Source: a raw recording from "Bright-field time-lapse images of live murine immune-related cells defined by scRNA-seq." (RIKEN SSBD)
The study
The depositors filmed single live mouse cells in bright field, then isolated each with an automated cell picker and assigned its type by single-cell RNA sequencing. One set covers three cell lines; the other, which includes this movie, covers primary peripheral blood mononuclear cells (CD4+ T, CD8+ T and B cells).

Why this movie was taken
It is one recording of many in a collection linking the bright-field images of single cells to their sequencing-defined type; it was not chosen for any event. It shows one primary CD4+ T cell. No treatment, stimulus or control is recorded; medium, temperature and substrate are unknown. Nikon Ti2-E inverted microscope, 20x objective, transmitted light, one focal plane. There is no fluorescent marker: grey levels are optical contrast and depend on focus. 30 frames, 1 min apart, 0 to 29 min. The field is a 32 x 32 µm crop, enlarged 4x by bicubic interpolation (0.08 µm per pixel as shown; original 0.32 µm), with one fixed contrast and no frames dropped or averaged. The crop appears to be re-centred on the cell in each frame (inferred), so travel across the dish cannot be read.

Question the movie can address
What do the cell's outline, size and internal texture look like over 29 min, and do they change?

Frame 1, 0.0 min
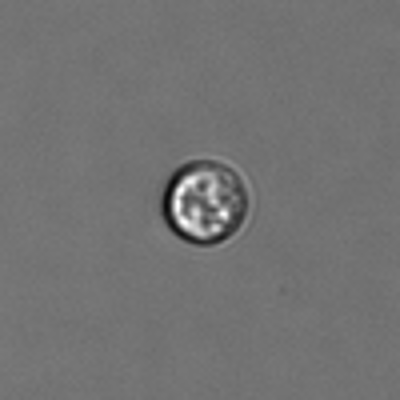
A circulating CD4+ T cell, here identified by its RNA, is a small helper lymphocyte: a nucleus with much condensed chromatin fills most of it, wrapped in a thin layer of cytoplasm holding a few mitochondria and the centrosome. In other work, resting T cells in suspension stay round because the cortical actin–myosin network under tension, with ERM proteins linking it to the membrane, resists protrusion, while short microvilli too fine to resolve here store spare membrane. Chemokine, adhesion or antigen-receptor signals break that symmetry, and the cell polarizes, extends a leading edge and trails a uropod. With no stimulus recorded, this movie asks whether the cell holds its shape, size and internal arrangement over 29 min.

At the start the cell is unpolarized: its outline is smooth and nearly circular, about 7 µm across, as expected for a small resting lymphocyte, with no lamellipodium, uropod or bleb. Its sharp refractile border fits an intact, unspread cell, though that alone does not prove viability. The coarse mottling inside probably combines chromatin clumps with overlying organelles, and the greyer, finely granular crescent along one side may be cytoplasm beside an off-centre nucleus. Uneven illumination or focus could also produce that asymmetry.

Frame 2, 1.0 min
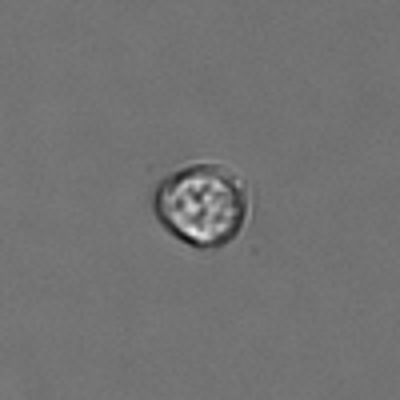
The T cell has broken its round symmetry within a minute. One side now bulges into a blunt corner beside a flattened stretch of membrane, and a paler, thin-looking rim widens on the opposite upper flank. The cell is still about 7 µm across, so this looks like redistribution of cytoplasm rather than swelling. The mottled, nearly round body inside probably is the nucleus, with cytoplasm gathered in the bulge and rim around it.

Actin assembly pushing the membrane, or local weakening of the cortex while myosin squeezes elsewhere, could each do this in under a minute; nothing here separates them. Rolling could bring an already irregular profile into view, and it or a focus shift could explain the rearranged mottling and weaker inner bright band. The crescent noted at the start is no longer distinct, so its reading as cytoplasm is weaker. One frame cannot show whether this is lasting polarity or a passing fluctuation, and no leading edge or uropod is established.

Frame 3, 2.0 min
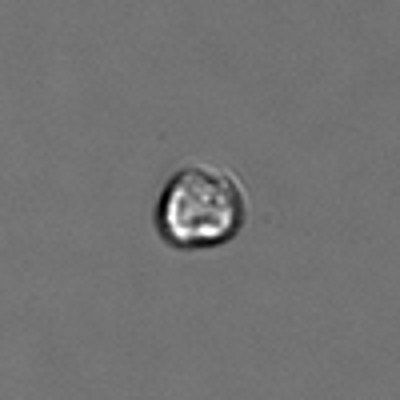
The T cell keeps deforming without holding a fixed direction: the blunt side bulge of a minute ago has been drawn in, and the cell is now dome-shaped, with a flattened side opposite a shallowly indented upper flank. That favours a passing shape fluctuation over stable polarity at that corner. At still about 7 µm across, the cell shows no clear swelling or shrinkage. Local cortical contraction could pull in the bulge while cytoplasm shifts elsewhere, but rolling could also turn it out of profile.

A grey, finely granular zone with a few bright spots now lies beneath the indented flank, next to where the pale rim was. It may be organelle-bearing cytoplasm beside a displaced or indented nucleus, which partly revives the earlier crescent interpretation. The indentation could be a membrane fold or the gap between small ruffles. The thicker dark border and stronger inner bright band suggest a focus or cell-height change, so the lost mottling is not evidence that chromatin reorganized.

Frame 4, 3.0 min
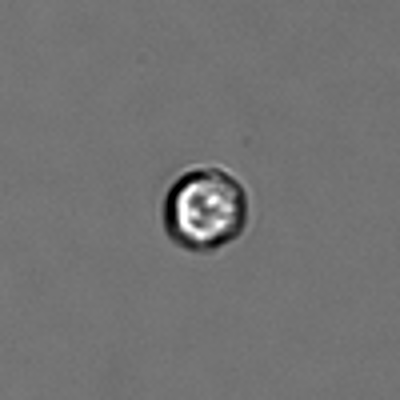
The T cell has pulled back toward a round shape, so the dome and indented flank lasted no more than about a minute or two, and no front or rear is being maintained. Cortical actomyosin tension probably drives this recovery, drawing local deformations back in and letting cytoplasm redistribute. The return is incomplete: the outline is slightly faceted, with a small notch at the top and a flattened lower flank meeting a blunt corner. The profile is slightly narrower but still close to 7 µm, which fits rounding up without requiring volume loss. Rolling to a rounder view remains possible.

The grey granular zone has shrunk to a narrow strip beside the upper flank, as expected if cytoplasm gathered there has spread around the nucleus. Coarse mottling is visible again within the nuclear region; its loss and return within two minutes supports a focus or orientation effect rather than chromatin remodelling.

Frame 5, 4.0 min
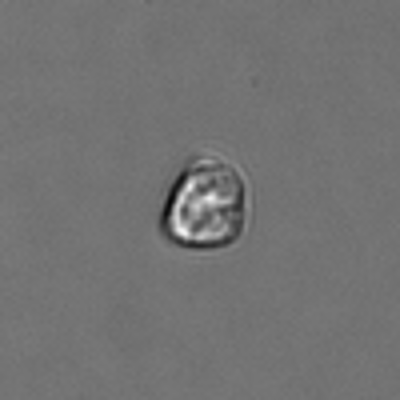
The T cell has broken symmetry again, more strongly than before. It has become a blunt-topped wedge, about 7.4 µm long and just under 7 µm wide, with a broad, smoothly rounded base. At its narrow end, where the small notch was, it has put out a shallow pale cap with a faint border. The cap could be a thin actin-driven protrusion. It could also be a small bleb, where pressure lifts membrane off a weakened cortex, with the dark line at its base marking the old cortex. One frame cannot separate these, or show that this end is a front.

The dark border and inner bright band have both weakened, so the cell may have flattened somewhat, or focus may have shifted; the slightly larger profile therefore does not show volume growth. A dark cleft now runs inward from one flank, perhaps a membrane fold or a nuclear indentation. The rounding at 3 min was evidently a pause between deformations rather than a return to rest.

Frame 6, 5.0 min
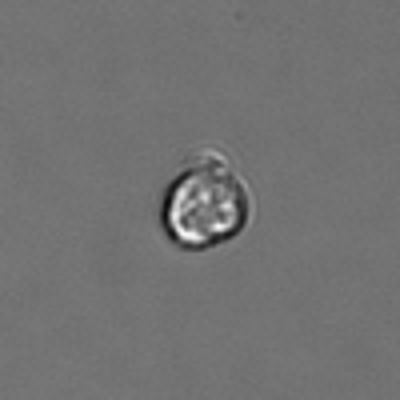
The T cell has kept its protrusion at the narrow end and extended it while the rest of the body has rounded up, the first local structure clearly to outlast one frame. The shallow cap is now a narrow, pale, hooked projection standing about 1.5 µm off a body still near 7 µm across, with a dark knot and a bright spot at its base. Its low contrast suggests a thin sheet, and its curled, uneven outline fits an actin-driven ruffle better than a smooth, freshly inflated bleb. A bleb wrinkling as actomyosin pulls it back remains possible, as does a small uropod-like tail, since direction of travel cannot be read.

The flank cleft is gone, so it was more likely a passing fold or a view effect than a lasting nuclear lobe. A shallow new dent has formed on the side roughly opposite the projection, probably local cortical contraction. The darker border suggests the body has become taller again, or that focus has shifted.

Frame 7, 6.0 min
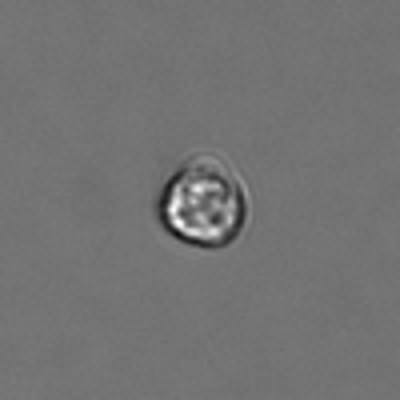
The T cell has kept the same end active but changed the kind of protrusion there: the narrow hooked projection has given way to a broad, smooth, nearly clear cap about 4 µm wide and 1.5 µm high. Active remodelling at this end has now lasted three frames, so this site is more persistent than the earlier bulges, though it is not established as a front. The smooth dome weakens my preference for a ruffle at 5 min. Cytoplasm filling a bleb would look like this, and in other cells a bleb expands for roughly 10-30 s and is then retracted over 1-2 min (PMC4632591), so the hook could have been an earlier one collapsing. A thin lamella seen face-on remains possible.

A dark arc now separates the cap from the mottled interior and curves down one flank. It is probably the nuclear edge, or cortex left behind as membrane lifted away. The opposite dent has smoothed into a slanted, flattened base, so that indentation was transient.

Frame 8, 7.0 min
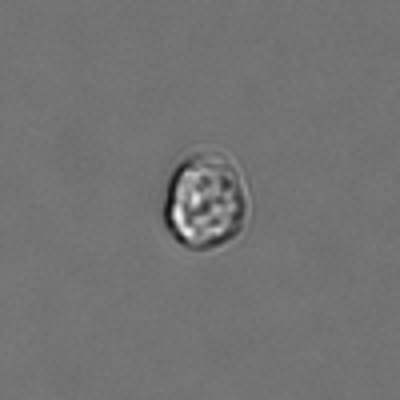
The T cell is now filling its clear cap from behind. The cap's outer edge has stayed about where it was, but mottled contents have moved up into it, leaving only a pale strip well under 1 µm deep. A bleb simply retracting would have drawn its edge inward, so the cell has more likely kept this bulge and pushed cytoplasm, and perhaps the nucleus, into it. The body is narrower, about 6.4 µm across and 7.7 µm long, which fits squeezing by cortical actomyosin along the flanks, though rolling could give the same profile.

The dark arc beneath the cap has gone. If it was old cortex, that cortex has broken down; if it was the nuclear edge, the nucleus has shifted or turned. The border has also faded along the upper and one lateral flank, so thinning or a focus change may account for some of this, including the newly distinct dark internal patches. The flattened part of the base has switched sides, again a short-lived deformation, while activity at the capped end has lasted four frames.

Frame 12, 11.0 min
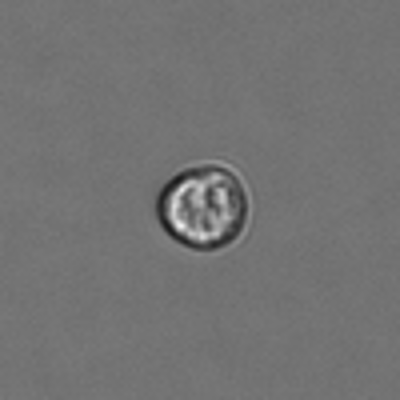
The T cell has lost its one persistent active site and gone back to changing shape in several directions. By 8 min the clear cap had been absorbed into a smooth oval, which fits cytoplasm filling the bulge and a cortex re-forming under its membrane. The cell then flattened along one upper flank and, by 10 min, became angular, with a blunt corner at the end of that flank, another low on the opposite side and a small notch above it. Within the next minute it rounded up to about 7.2 by 6.9 µm, keeping one blunt taper. So the capped end was a site active for a few minutes, not a stable front.

Cortical tension probably drives this fast rounding, though rolling could contribute. The even, dark border suggests a taller cell or a focus change. The interior now looks split by a dark cleft below a shallow inward dip, possibly a nuclear fold, but the texture has rearranged every minute, so orientation or focus may explain it. Nothing indicates net growth.

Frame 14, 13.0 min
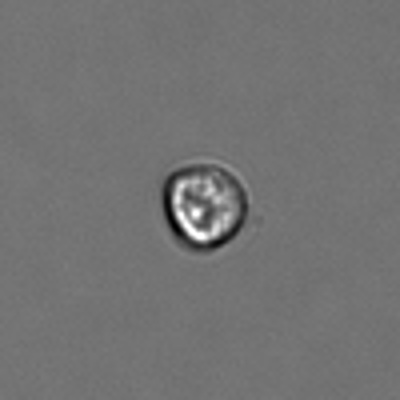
The T cell rounded up almost fully, then deformed again within a minute, so its cortex is still being remodelled without settling on a front. By 12 min it had drawn in its blunt taper to become nearly circular, about 7 µm across. It has now flattened along the lower flank on that same side, with a blunt corner above it and a faint grey fringe below that could be a thin membrane fold or sloping, out-of-focus edge. Local actomyosin contraction probably flattens this flank while cytoplasm shifts elsewhere; size has not clearly changed.

The dark cleft at 11 min vanished within a minute, so it was probably not a lasting nuclear fold. A bright spot, present for two frames at nearly the same place inside, may be an organelle, a nuclear feature or light focused by the rounded cell. The mottling around it does not carry over between the two frames, so the spot alone cannot show that the cell kept its orientation. Granular material along the opposite flank at 12 min suggests cytoplasm beside an off-centre nucleus, though focus also changed.

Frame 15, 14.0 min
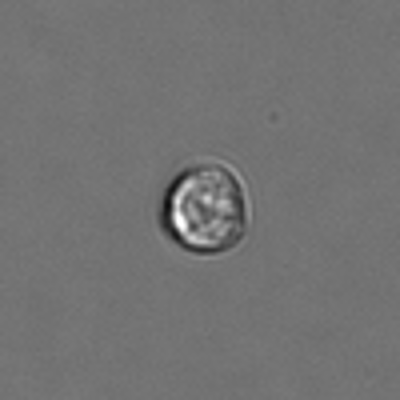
The T cell has moved its deformation to another flank again: the side that had flattened a minute ago has filled out into a rounded shoulder, while the roughly opposite flank is now straight. It remains about 7 µm across, so cytoplasm has probably shifted inside a nearly constant volume as cortical contraction eased on one side and rose on the other. At the lower end of the new flat flank, the cell has a blunt corner holding a grey, low-contrast pocket about 1 µm deep. This could be a little organelle-poor cytoplasm gathered there or a shallow bulge just forming, but one frame cannot establish a protrusion.

The compact bright spot is no longer where it held for two frames. A dimmer one lies nearer the centre, about 1.5 µm away, and may be the same feature displaced or turned, or a different focusing of light. The cell may therefore have rolled in this interval, which could also have brought a different facet into profile.

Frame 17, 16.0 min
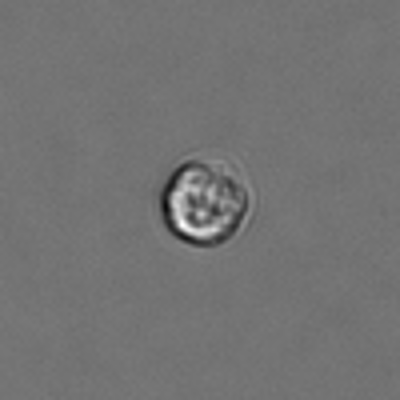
The T cell has gone through another angular phase and mostly rounded up, but one upper flank has not closed smoothly. By 15 min its base had narrowed to a blunt point and another corner stood out on one side, while the flank that had been flat had filled out with grey, low-contrast material. A minute later both corners were gone and the body was about 7 µm across. Cortical tension probably drew them in, with cytoplasm shifting inside a roughly constant volume, though rolling could have turned them out of profile.

At the upper flank the dark border now curls inward into a notch, bridged by a faint, pale cap about 2.5 µm wide and 1 µm deep. This resembles the cap at 4 min and could be a thin actin-driven fold or a small bleb over a locally weak cortex. The grey pocket at 14 min did not grow where it was, so it was not a forming protrusion there. The interior has rearranged again, yet a weaker bright spot lies within about 0.5 µm of where one stood at 12-13 min. It may be the same structure back in view, or light focused the same way whenever this side rounds up, so its shift at 14 min is poor evidence for rolling.

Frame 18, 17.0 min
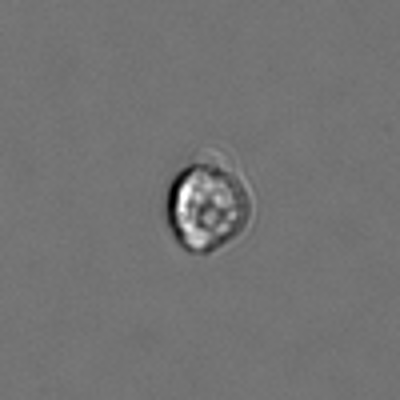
The T cell has enlarged the cap on its upper flank into a clear protrusion, now about 2.5-3 µm wide and 1.5 µm high, repeating the shallow-cap-to-protrusion sequence of 4-6 min. The notch beneath it has closed and a dark border now runs across its base, so the notch was probably the cap's early margin rather than a lasting fold. Cytoplasm lifting membrane off that border would make a bleb; the faint, uneven outline also fits a thin actin-driven ruffle.

Along the adjoining flank, a grey, finely granular band up to about 1 µm wide has appeared, while the coarse contents sit toward the opposite side. This probably is organelle-poor cytoplasm beside a displaced nucleus, and could mean this side is thinning, though tilt would also give one faint and one sharp border. The body, still about 7 µm, now tapers to a blunt base with a straight lower flank. The compact bright patches inside may be organelles or chromatin features, but focus has changed too much to call them new.

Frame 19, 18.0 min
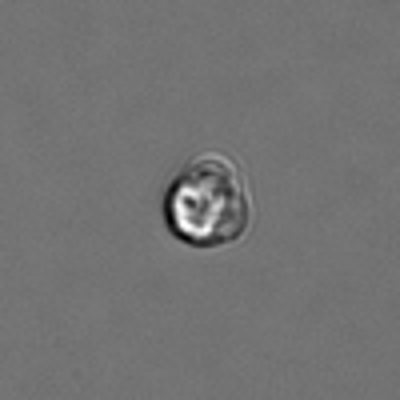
The T cell has kept its upper site active and reshaped the protrusion there, from a faint, uneven cap into a smooth, sharper-edged dome about 3.5 µm wide, while the rest of the body has rounded up. This repeats the ragged-to-smooth change of 5-6 min and favors a pressure-filled bulge over a thin ruffle, although a folding lamella is still possible. The dark border at its base has broken into uneven patches, as if old cortex is being dismantled and cytoplasm is entering; the nested arcs within it may partly be diffraction fringes.

Overall length, cap included, has fallen from about 8.5 to about 7.7 µm as the blunt base was drawn in and the straight lower flank filled out. Cortical contraction at the base probably shifted cytoplasm sideways, without evident volume change. The grey side zone is now broader and patchier beside a bright, heart-shaped region whose cleft faces the dome. That could be an indented, displaced nucleus, but focus or rolling may produce the same pattern.

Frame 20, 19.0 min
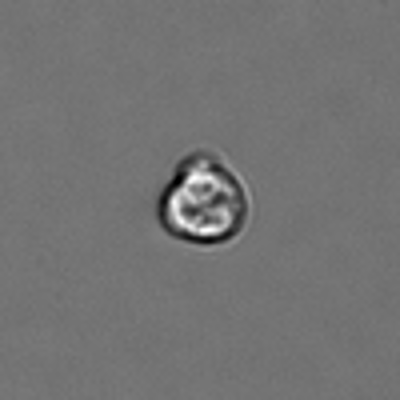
The T cell is filling and narrowing its bulge at the upper site rather than simply withdrawing it. The pale dome has become a denser grey cap, still about 1-1.5 µm high, set off on one side by a sharp notch while the opposite shoulder has straightened into the body. Bright, mottled contents now reach the cap's base, where a bright spot interrupts the dark border. Cytoplasm has probably moved in while cortex re-forms under the bulging membrane and actomyosin tightens beside its neck, much as at 6-7 min. The cap also sits farther toward the notched side, so rolling or a second, adjacent bulge is possible.

The body has become pear-shaped, about 7 by 7.5 µm, without clear growth. The broad grey side zone has largely given way to coarse mottling, and the heart-shaped cleft is gone, so that cleft was probably not a lasting nuclear indentation. Stronger, more even borders point to a rounder, taller cell or a focus change, which also limits any reading of the new dark patches.

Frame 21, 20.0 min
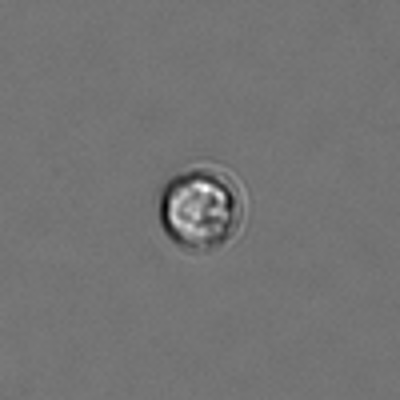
The T cell has lost the cap at its upper site after four frames of activity, about as long as the first active site lasted at 4-7 min, and has returned to a nearly circular body. Length within the dark border has dropped from about 7.5 to just over 6 µm, leaving only a slight shoulder near the old notch. The last step was therefore probably cortical retraction, which weakens my 19 min reading of a bulge mainly filled in place. Rolling could also have turned the cap out of profile.

A pale crescent about 1 µm wide now borders one lateral flank, outside the dark line. If it is clear cytoplasm under newly lifted membrane, the cell still spans about 7 µm and has only shifted its bulge. However, nested arcs and a fainter ring around much of the cell suggest diffraction from a focus change, so neither a new bleb nor volume loss is established. The same caution applies to the softened, rearranged mottling and the faded lower border.

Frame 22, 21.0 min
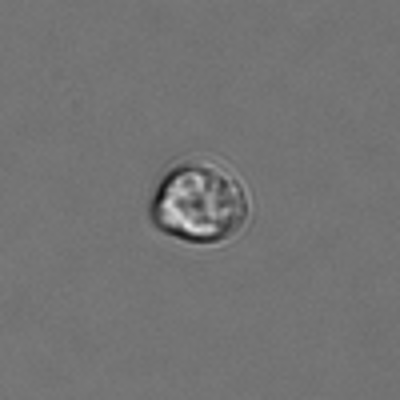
The T cell has lengthened across its lateral axis. The dark line that bounded the pale crescent a minute ago has broken into scattered patches, and mottled contents now reach a thin, smoothly curved outer border. If that crescent was clear cytoplasm under lifted membrane, the cell has now filled it, as the earlier domes were filled. But the cell has also stretched beyond its earlier span, so a new bulge of the whole flank would look the same, and the crescent is not confirmed.

At the opposite end the cell has drawn into a blunt corner above a slanted, slightly hollowed lower flank, where local actomyosin contraction may be squeezing contents toward the other side. The cell is now about 7.7 µm long and 6 µm across. The bulging side's border is faint, but it has been fainter than the opposite one in every frame so far. Lighting or tilt therefore probably explains that difference better than local thinning, and the larger profile does not show growth. Rolling could also have turned a longer axis into view, and a front-rear axis is not established.

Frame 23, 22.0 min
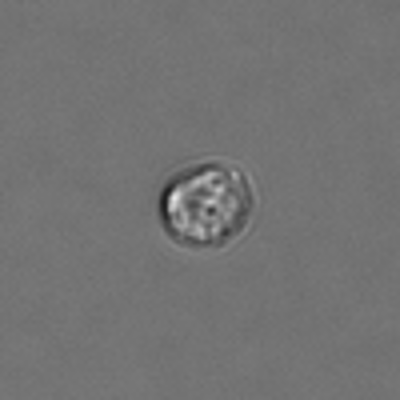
The T cell is drawing its elongated body back toward round while moving the flattened region to another flank. The blunt corner and hollow beneath it have filled into a smooth curve, while the upper flank on that side, rounded a minute ago, is now straight and slightly indented. Length has fallen from about 7.7 to 7.3 µm and width has risen from 6 to nearly 7 µm, which fits cytoplasm moving sideways without clear volume change as cortical contraction relaxes on one flank and tightens on its neighbour.

The opposite side now holds a grey, fine-textured strip under 1 µm wide outside the mottled contents. It is probably organelle-poor cytoplasm, so any filling of the bulge at 21 min was at most partial. This side's faint border is not a new feature, having been weaker than the other side's since the start. A difference that keeps its direction while the outline and interior keep changing is more likely set by lighting or tilt than by a fixed part of the cell, so it cannot show whether the cell has turned. The new compact dark spot near the centre could be a chromatin clump, an organelle or a focus effect.

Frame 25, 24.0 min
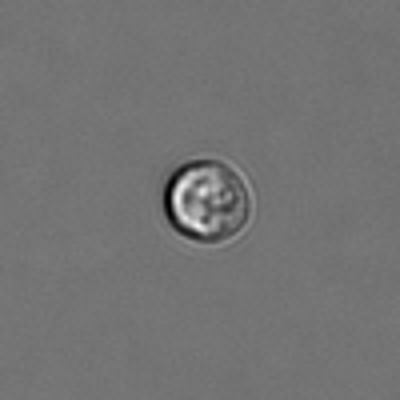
The T cell has rounded up again after briefly shifting its long axis. By 23 min it was about 7.5 µm long and 6.4 µm wide, stretched roughly crosswise to its elongation at 21 min. The flattened upper flank had filled out, while the opposite, lower-contrast side had tightened into a straight flank and a blunt corner, with a pale strip outside its dark line. A minute later the corner was gone and the cell was nearly circular, about 6.9 by 6.7 µm. Cortical actomyosin tension probably drove this recovery, moving cytoplasm within a roughly constant volume, though rolling could contribute.

The same side now holds a finely granular crescent about 1 µm wide, probably organelle-poor cytoplasm beside an off-centre nucleus. A similar granular zone lay on this side at 0, 12 and 17 min, and its border has been the weaker one throughout, so this is not a state that began at 20 min. Lighting or tilt that makes the two sides look different would explain the recurrence without stable polarity. The thick opposite border suggests a taller cell or focus change, and the central dark spot cannot be followed.

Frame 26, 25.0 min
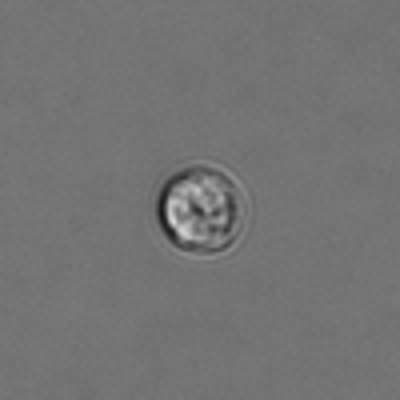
The T cell has changed the shape of its lower-contrast lateral side while the rest of the body stays nearly round, about 7 µm across and without clear growth. The finely granular crescent there has become a paler, clearer pocket just under 1 µm deep, bounded inside by a dark arc. The lower border curves outward past the end of this arc, so a real, faint outer edge is more likely than diffraction alone. That edge has hardly advanced, so cortex and contents may have drawn inward beneath it, rather than membrane inflating outward. The arc could also be the edge of an off-centre nucleus.

This resembles the 20 min crescent. A locally weak cortex on this side would give repeated pockets, but faint structures may also be easier to see here, where the dark border has been weaker all along, and rolling could bring a similar profile back. Lasting polarity is still not shown. The opposite lower flank has straightened slightly, probably by local contraction. The thinner opposite border suggests flattening or a focus change, so the new central dark patch cannot be assigned to chromatin or organelles.

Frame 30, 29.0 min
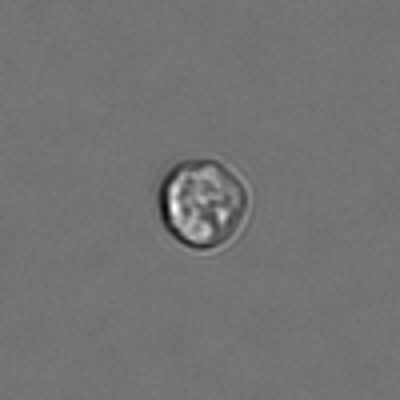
The T cell ends as it has behaved throughout, still deforming and recovering without settling on a front. By 26 min contents had filled most of the clear lateral pocket, while the opposite side narrowed to a blunt taper and a small pale cap stood on the upper flank. A minute later the taper had eased and a pale crescent bordered the lower lateral flank. By 28 min the cell was nearly circular, with only a faint ring outside a patchy lateral border. It is now faceted, with a straight upper flank meeting a blunt lateral corner, and a grey, probably organelle-poor zone below.

Pale pockets keep appearing on this broad side, but its border has been fainter than the opposite one from the first frame to the last, while the outline and interior rearranged every minute. A contrast difference that stays put in this way is probably optical, from lighting or tilt, so a weaker cortex on this side is not supported by it. At about 7 µm, the cell shows no net growth, spreading or lasting polarity. Such ongoing remodelling fits a living, active cortex, but rolling and focus changes limit any reading of nuclear or organelle movement.

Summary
A small CD4+ T cell keeps its shape through a balance: actomyosin tension rounds the cortex, while local weakening or actin assembly lets parts of the surface bulge. No molecule was labelled, so this mechanism comes from other work. Here the cell began smooth and nearly circular, about 7 µm across, and lost that symmetry by 1 min. It then alternated between angular or flattened shapes and near-round ones (3, 12, 20, 24 and 28 min), often within a minute. A site on its upper surface made a pale cap, a hooked projection and a clear dome at 4-7 min, and was absorbed by 8 min. A similar cap appeared at 16 min, became a smooth dome by 18 min and was gone by 20 min. Pale pockets then came and went on one lateral side, whose border was the fainter one throughout the movie. The cell ended faceted at 29 min, still about 7 µm across. Blebbing may explain the domes, but thin ruffles and rolling remain possible.

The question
Partly answered. The outline clearly changes: compare the circle at 0 min, the projection at 5 min, the flat flank at 14 min and the facets at 29 min. Size shows no lasting trend: the projected area in the first and last five minutes differs by about 1%, and the narrower dark border at 20 min sits inside a fainter outer ring. Because height is unseen, constant volume is inferred, not measured. Internal texture also changes, from coarse mottling to granular zones, clefts and bright spots. From one minute to the next it is generally no more alike than between frames far apart, even if turning is allowed for. Rolling, focus and one-minute sampling therefore prevent assigning features to chromatin, nucleus or organelles. Travel across the dish cannot be read.

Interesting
First, two protrusion episodes, each about four minutes long, followed a similar course from shallow cap to smooth dome to loss. This could be bleb inflation with cortex re-forming beneath it; elsewhere one bleb expands for 10-30 s and retracts over 1-2 min (PMC4632591), so each episode could hold more than one. My confidence is moderate to low, because T cells are thought to move mainly with lamellipodia or filopodia, and lowering Arp3 is what made mouse CD8+ T cells bleb (PMC7028084). Imaging every second or two with membrane and F-actin reporters would help; Arp2/3 inhibition should remove ruffles but spare or increase blebs, and myosin inhibition should suppress blebs.

Second, the cell deformed repeatedly without keeping a front, although no stimulus is recorded. Two other CD4+ recordings from this collection change outline at a similar pace, so this cell is not exceptional. In human naive T cells, CCL21 gives stable polarity while S1P-rich serum gives only transient polarization (PMC10562802), so serum in the unknown medium is one possible cause, beside partial activation or stress from isolation. The lack of lasting polarity is fairly clear, its cause unknown; comparing serum-free medium, serum, and chemokine with ICAM-1, with a viability dye, would test this.

Third, pale pockets recurred on one lateral side, which might suggest weaker membrane-cortex attachment, but an optical cause for that side's appearance is more likely. Its border was fainter than the opposite one in all 30 frames while the cell's shape and interior kept changing, and most other recordings examined also hold a fixed bias, in differing directions. Rotating the dish would show whether the faint side stays with the light or with the cell; imaging ezrin and a nuclear dye in three dimensions would then test for a real asymmetry.

